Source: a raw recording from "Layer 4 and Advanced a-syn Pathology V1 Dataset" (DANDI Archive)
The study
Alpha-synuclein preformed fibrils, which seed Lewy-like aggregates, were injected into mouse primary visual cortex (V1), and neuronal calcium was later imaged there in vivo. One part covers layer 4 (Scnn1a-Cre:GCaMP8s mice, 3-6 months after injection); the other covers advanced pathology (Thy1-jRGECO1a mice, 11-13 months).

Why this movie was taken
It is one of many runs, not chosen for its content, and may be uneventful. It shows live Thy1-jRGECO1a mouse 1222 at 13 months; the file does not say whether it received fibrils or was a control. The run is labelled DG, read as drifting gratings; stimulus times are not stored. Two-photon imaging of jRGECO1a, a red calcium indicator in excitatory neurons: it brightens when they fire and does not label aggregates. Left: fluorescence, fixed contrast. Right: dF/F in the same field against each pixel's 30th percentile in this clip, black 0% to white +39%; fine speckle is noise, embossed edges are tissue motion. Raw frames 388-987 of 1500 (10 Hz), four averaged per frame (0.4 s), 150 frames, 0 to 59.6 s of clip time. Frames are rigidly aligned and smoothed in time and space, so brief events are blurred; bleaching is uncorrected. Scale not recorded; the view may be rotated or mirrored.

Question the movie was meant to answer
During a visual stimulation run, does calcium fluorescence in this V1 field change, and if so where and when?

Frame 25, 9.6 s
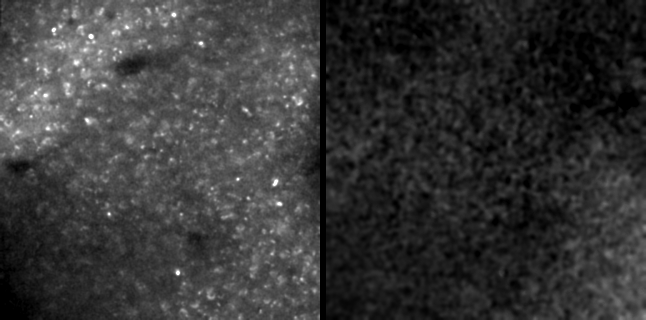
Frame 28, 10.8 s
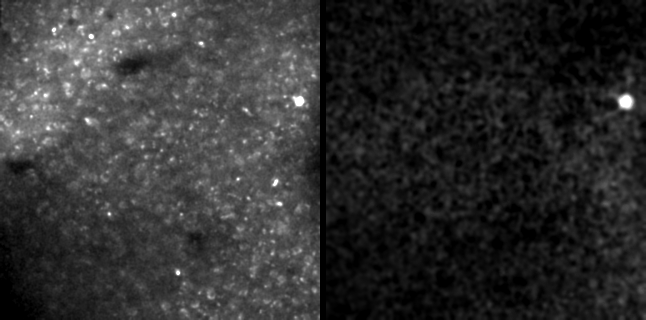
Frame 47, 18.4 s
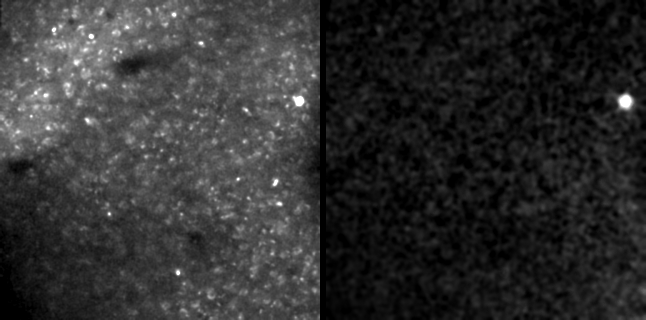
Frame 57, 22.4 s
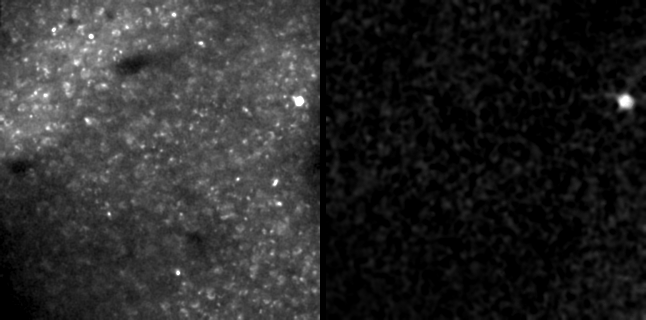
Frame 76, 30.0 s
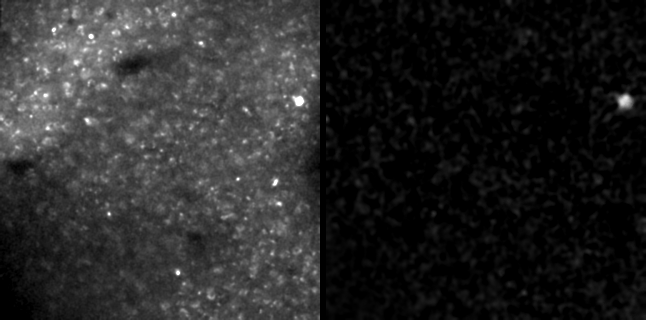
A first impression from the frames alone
A single neuron switches into a calcium plateau lasting about 30 s, with elevated signal for nearly 50 s. Seen: the soma is quiet to 8.8 s and climbs at 9.6-10.8 s to at least about 2.4 times its quiet level. It stays at or near the ratio ceiling for many seconds, holds a high fluctuating level to about 40 s, and is still partly raised until about 57 s, while no other soma joins. Known: jRGECO1a signals after grating responses in these mice fall within a fraction of a second, so the indicator alone cannot hold the level. Inference: persistent firing or a plateau potential, a single-cell seizure-like state, or failing calcium extrusion or store release. The later fall argues against irreversible overload. Saturation hides whether the plateau is made of separate bursts.

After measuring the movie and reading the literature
One neuron stays calcium-bright for nearly fifty seconds
In one aged mouse from a Parkinson-type protein study, a single brain cell in the visual cortex lit up within about a second, stayed bright with calcium for half a minute while no other cell in view joined it, and then came partway back; a similar-looking event appears in one cell of a second mouse.

What caused this event cannot be tested here: there is no voltage, treatment group, aggregate label or laser power. What can be tested is whether one cell really stays bright, and it does.

A neuron near the right edge of the V1 field shows a dim, ring-shaped soma for nine seconds. Between 9.2 and 10.4 s it climbs from about 205 units past the display ceiling of 413. The soma then clips, so I followed the unclipped halo around it. From 11 to 39 s the halo never falls below 64% of its maximum; it is under half by about 43 s and fades in the last seconds. The soma still ends about 1.5 times above its start. Processes leaving it brighten too and fade around 40 s, before the soma. No other place in the field rose by more than 12% at onset or in any part of the plateau. Surroundings shifted by a quarter of a pixel at most.

Averaging could not have made this from well-spaced ordinary transients. Passing simulated ones through the same steps gives 0.8-1.6 s for a single transient and, for bursts 2 s apart, troughs deeper than those seen. Bursts about every second or faster would look the same as a plateau. Small waves on the plateau follow the local field, but 116 other spots fluctuate as much. The clip is 60 s of a 150 s run, so repeats before or after are unseen.

It is rare but not unique: 2 cells in 2 of 6 movies, one each in mice 1222 and 1215. The second rises at about 33 s and is still high 27 s later, when its clip ends, with steady surroundings and no partner. Four movies have none, including both others of mouse 1222, whose fields could not be matched to this one. Two weaker slow rises, one in each of two movies, may blur the line between this and drift.

Because grating responses in younger Thy1-jRGECO1a mice halve in 110-180 ms, I infer continued calcium entry, through firing or depolarisation, or failing clearance. A heavily loaded, sick or laser-stressed cell remains possible. Against a general clearance defect, the nearest study I opened, in fibril-seeded S1, found hyperreactivity but unchanged transient kinetics; it averaged isolated transients. Slice work shows hyperexcitable aggregate-bearing neurons and drug-induced plateaus lasting seconds. What remains as new is a lone neuron held high for tens of seconds in vivo. The dataset record does not mention it, the source paper was not found, and ten searches do not prove absence.

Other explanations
1. Calcium dysregulation without sustained firing (failed extrusion, store release, leak, sick cell): about 0.3. For: slow, stepwise, incomplete recovery. Against: nothing decisive.
2. Laser- or heat-induced response of a single cell: about 0.13. For: continuous scanning. Against: only one cell in each field, and it partly reverses. Power not recorded; no paper found in a check or 23 settled it.
3. Cell moving into focus: about 0.03. Against: soma visible beforehand, neighbours unchanged, shift <=0.25 px. For case 2 the soma was hardly visible beforehand, so its evidence rests on the stable surroundings.
4. Ordinary transients merged by averaging: about 0.02 if spaced 2 s or more. Trains about every second or faster cannot be told from a plateau and count as sustained firing.
5. Non-neuronal or autofluorescent object: about 0.02. Against: ring-like soma, processes, fast onset.
6. Display: the dark 'below-reference' patch before onset IS an artefact of the 30th-percentile reference. The event is present in the fluorescence panel, so it is not. Clipping flattens the core and hides the true peak.

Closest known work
NEAREST: PMC8643497 (opened): awake two-photon calcium imaging 9 months after striatal alpha-synuclein fibrils. Same: fibril model, cortex, single-cell calcium. Differs: S1; larger transients and whisking hyperreactivity but UNCHANGED decay kinetics, from averaged isolated transients. This weighs against a general clearance defect in fibril-seeded cortex, but would not reveal rare events. It cites Reznichenko 2012 (not opened) for slower decay in alpha-synuclein overexpressing mice. Left as new: a lone cell held high for tens of seconds in vivo.
PMC11733020 (opened by passages): aggregate-bearing M2 neurons are hyperexcitable in slices. Differs: no in vivo calcium.
PMC11630621 (opened by passages): muscarinic plateau potentials with persistent firing for several seconds in rat L2/3 cells. Differs: slice, drug-induced, electrical.
PMC6181368 (opened by passages): Thy1-jRGECO1a, V1, half-decay 110-180 ms. Differs: younger mice; no prolonged events in the passages read.
PMC11060715 (opened by passages): post-stroke cortical imaging; nothing comparable there.

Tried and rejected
Focus shift and drift: rejected. Bursts locked to the field: the plateau correlates with the local field (0.68-0.73, above the 0.64 90th percentile of 116 spots), but its size is ordinary, so no burst claim. A 4.0 s field rhythm, probably the stimulus cycle (inference), is strong in four grating runs, weak in rec_16238602 and not among the top periods of the spontaneous run; the soma has no clear 4 s component (R2 0.05-0.09). Following the same cell in the other two 1222 runs: no match found (best correlation 0.10, the same as for a different mouse; self control 0.965), so recurrence in this cell is untestable. Nuclear filling: not judged, because clipped. End-of-clip patch at y~210, x~194: a separate event.

